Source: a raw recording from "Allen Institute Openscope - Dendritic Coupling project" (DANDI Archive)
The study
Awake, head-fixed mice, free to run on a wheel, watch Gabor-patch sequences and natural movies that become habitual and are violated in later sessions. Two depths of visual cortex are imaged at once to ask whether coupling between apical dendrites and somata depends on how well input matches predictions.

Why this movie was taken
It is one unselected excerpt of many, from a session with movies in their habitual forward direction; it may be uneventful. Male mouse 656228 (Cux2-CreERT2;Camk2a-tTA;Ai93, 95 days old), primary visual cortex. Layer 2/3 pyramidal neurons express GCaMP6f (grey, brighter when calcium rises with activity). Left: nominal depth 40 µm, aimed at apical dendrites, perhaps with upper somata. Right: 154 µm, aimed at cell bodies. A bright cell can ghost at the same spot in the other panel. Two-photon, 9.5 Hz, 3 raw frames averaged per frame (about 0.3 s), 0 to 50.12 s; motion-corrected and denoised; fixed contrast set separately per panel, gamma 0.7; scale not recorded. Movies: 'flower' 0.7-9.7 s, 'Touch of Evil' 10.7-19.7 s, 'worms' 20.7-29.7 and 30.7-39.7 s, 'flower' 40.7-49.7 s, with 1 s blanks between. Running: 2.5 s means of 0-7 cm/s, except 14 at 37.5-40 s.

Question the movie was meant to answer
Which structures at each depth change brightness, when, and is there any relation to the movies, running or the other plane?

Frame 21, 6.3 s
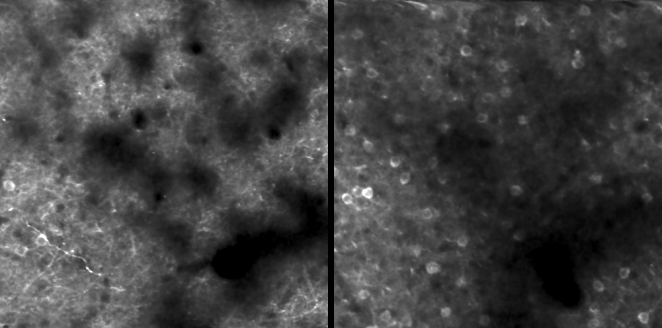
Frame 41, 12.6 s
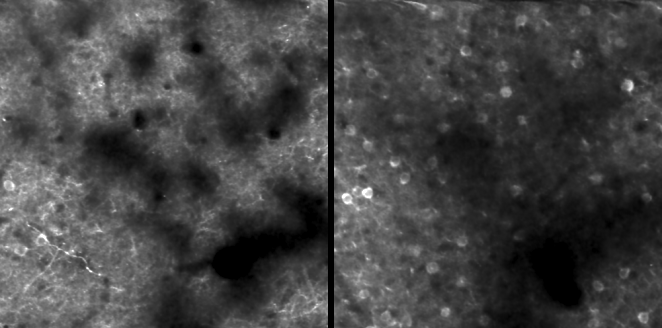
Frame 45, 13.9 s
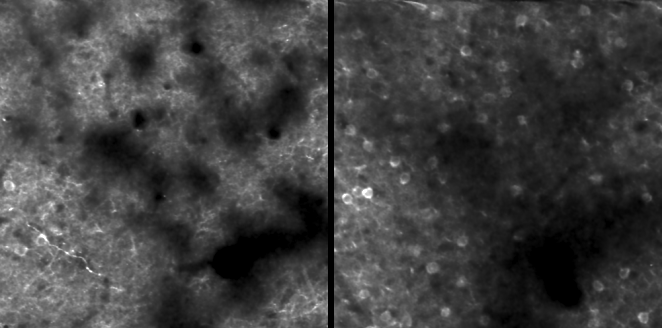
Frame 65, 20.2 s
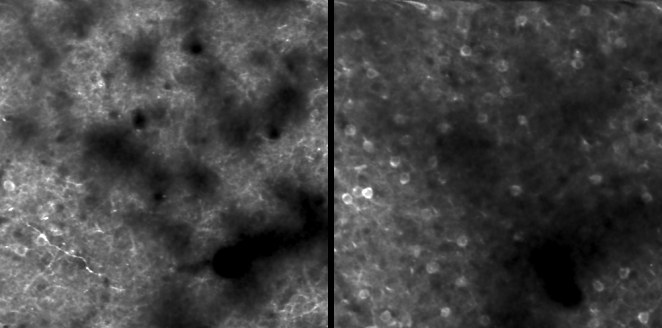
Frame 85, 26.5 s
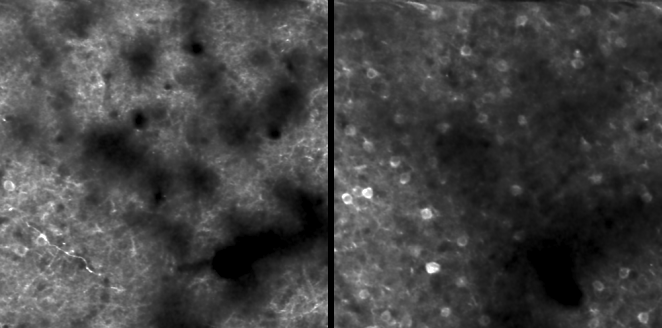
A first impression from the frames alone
Early pair may signal a change of movie, not just movie onset. Seen: the pair fires early in 'flower', 'Touch of Evil' and the first 'worms'. The ring's response grows from modest (1.3 s) to strong (11.3 s) to saturated (21.4 s). Both cells are silent at the second 'worms', and only the ring rises modestly in the second 'flower' (41.9 s). The second 'worms' is the only onset in this excerpt known to repeat the movie just shown. Inference: these cells may respond when the movie differs from the previous one, through stimulus-specific adaptation or a short memory of content. Confound: this is also the only onset preceded by a large shared rise in both planes, so a change of state could have suppressed the response. What preceded the first 'flower' is not given.

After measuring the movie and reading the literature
Movie-start cells do not strictly track movie changes
Two nerve cells in one mouse's visual cortex looked as if they fired only when a film clip differed from the last one, but in a second recording from the same day of age they also fired for repeated clips, and one stayed silent when the film changed; too few clips were shown to rule out a weak preference for change.

Two tests that the idea needs could not be run: matching by pupil, and using every presentation of the session. What follows concerns two cells in one mouse, with eight usable movie starts.

The first reader described the clip correctly. In the 154 µm plane a ring-shaped soma (A) and a slower-fading neighbour (B) light within about 1.2 s of the first three starts. Both are silent at the repeated worms, and only A responds, modestly, to the second flower. The silences are genuine, at 0.01-0.02 dF/F. The growing response belongs to A alone, is partly clipped, and is confounded with movie identity.

The proposal that the cells signal a change of movie rested on one repeat. Another recording at the same age shows the same two cells where expected (local match 0.97 and 0.92), during Touch of Evil followed by flower four times. A is silent at the change to flower and saturates at the third repeat. B responds at the change and at two of three repeats. Each can fire without the other. A strict change rule is therefore contradicted: three of six cell-by-repeat cases are strong responses and one of two cell-by-change cases is a silence.

A weak bias is undecided. Pooled, the cells respond at 6 of 8 changes and 3 of 8 repeats, and mean responses lean the same way in both (exact p 0.33 for A, 0.10 for B, 0.11 together). With content held to flower, the counts are 2 of 4 and 3 of 6. The population is mixed: counts of responders show no consistent direction, while summed response leans to change in three of four recordings, including the two in other mice split one each way.

The shared brightening before the missed worms is real and may have contributed there, where both cells failed together. Misses also happen without it.

The favoured reading, about 70% likely and inferred, is ordinary variability of sparse cells. That they are driven by movie starts is itself only moderately supported: shift tests give p 0.025 for B and 0.075 for A, both fire at other times too, and somata in general did not favour starts in three of four recordings. Fourteen days later, under reversed clips, neither responded strongly in the 2.5 s after a start, although both fired near 28 s.

Stochastic, gain-variable movie episodes in mouse V1 are known (PMC8397750), as is pupil-linked gain (PMC8397766). Adaptation is known for gratings (PMC12803279). Nothing established here is new. The record reports nothing on the point.

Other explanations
(1) Strict change signal or complete repeat suppression: about 1%; contradicted by 3 strong responses to repeats and A's silence at a change in rec_15984904. (2) Partial bias toward changes, or adaptation for worms only: about 15%. For: 6/8 against 3/8 (4/8 at the lowest threshold); exact permutation p 0.33 A, 0.10 B, 0.11 both pooled; 0.44, 0.125, 0.19 within recording, where only 16 arrangements exist, so power is very low. Against: flower alone gives 2/4 changes and 3/6 repeats (4/6 at the lowest threshold). Worms is repeated once only. (3) State change at the shared rise suppressed the second-worms response: not excluded for that one trial, perhaps 25% as a contributor, overlapping the main reading. As a general cause: misses also occur without such a rise (B at 30.8 s in rec_15984904 and 40.7 s in main), and pre-onset level does not track response (rank correlation A -0.04, B -0.27, n=10, not significant). (4) Movement, ghost or display artefact: under 2%. (5) Onset coincidence by chance: not excluded for A, less likely for B.

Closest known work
Nearest, PMC8397750 (opened, passages read): mouse V1 L2/3 responses to repeated natural movies are sparse episodes, precisely timed but 'stochastic', with variable gain. Same: L2/3 calcium imaging in awake mice, episodes that vary between presentations. Differs: 30 repeats of a clip, no change-versus-repeat contrast seen. What is left as new: nothing established, only an undecided weak bias. PMC8397766 (opened, passages read): movie response gain correlates moderately with pupil size (r = 0.31). Differs: no order effect seen. PMC12803279 (opened, passages read): strong stimulus-specific adaptation and deviance detection in V1 L2/3; same mechanism as the first reader's proposal, but with 0.5 s gratings rather than 9 s familiar movies. PMC10860604 (opened, passages read): pattern violations in somata and apical dendrites with Gabors. PMC10192216: not opened, abstract only.

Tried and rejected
Population version, responding somata for the same movie after a change v after repeats: worms 4 v 6 (main), flower 2 v 2, 3, 6 (rec_15984904), Touch of Evil 7 v 3, 6 (rec_15985216), flower 7 v 10 (rec_15985553). Summed dF/F runs the other way for worms (2.87 v 1.26), is lower on 2 of 3 repeats in rec_15984904 (1.31 v 1.07, 1.15, 3.62), and lower on both repeats in rec_15985216 (3.31 v 1.48, 2.97); it is higher in rec_15985553 (6.71 v 9.72). So direction is mixed, and summed signal leans to change in three of four recordings. The idea that movie starts drive the population generally was also not supported: mean responders at onsets v control windows were 4.8 v 2.0, 4.6 v 4.1, 5.6 v 7.9 and 6.0 v 9.4. Positive control, picked after the fact: a soma in rec_15985553 gives 0.94, 1.84, 2.08 to three flowers and 0.01 to worms and Touch of Evil. Threshold, window and ROI radius were varied (24 settings). Running means of 2.5 s are too coarse to match state. Unresolved: whether rec_15984904 is the same session (150 v 154 um, same age), and what preceded the first movie of each clip; both first onsets are left out of the counts. Because contrast and clipping differ between recordings, amplitudes are not ranked across them.

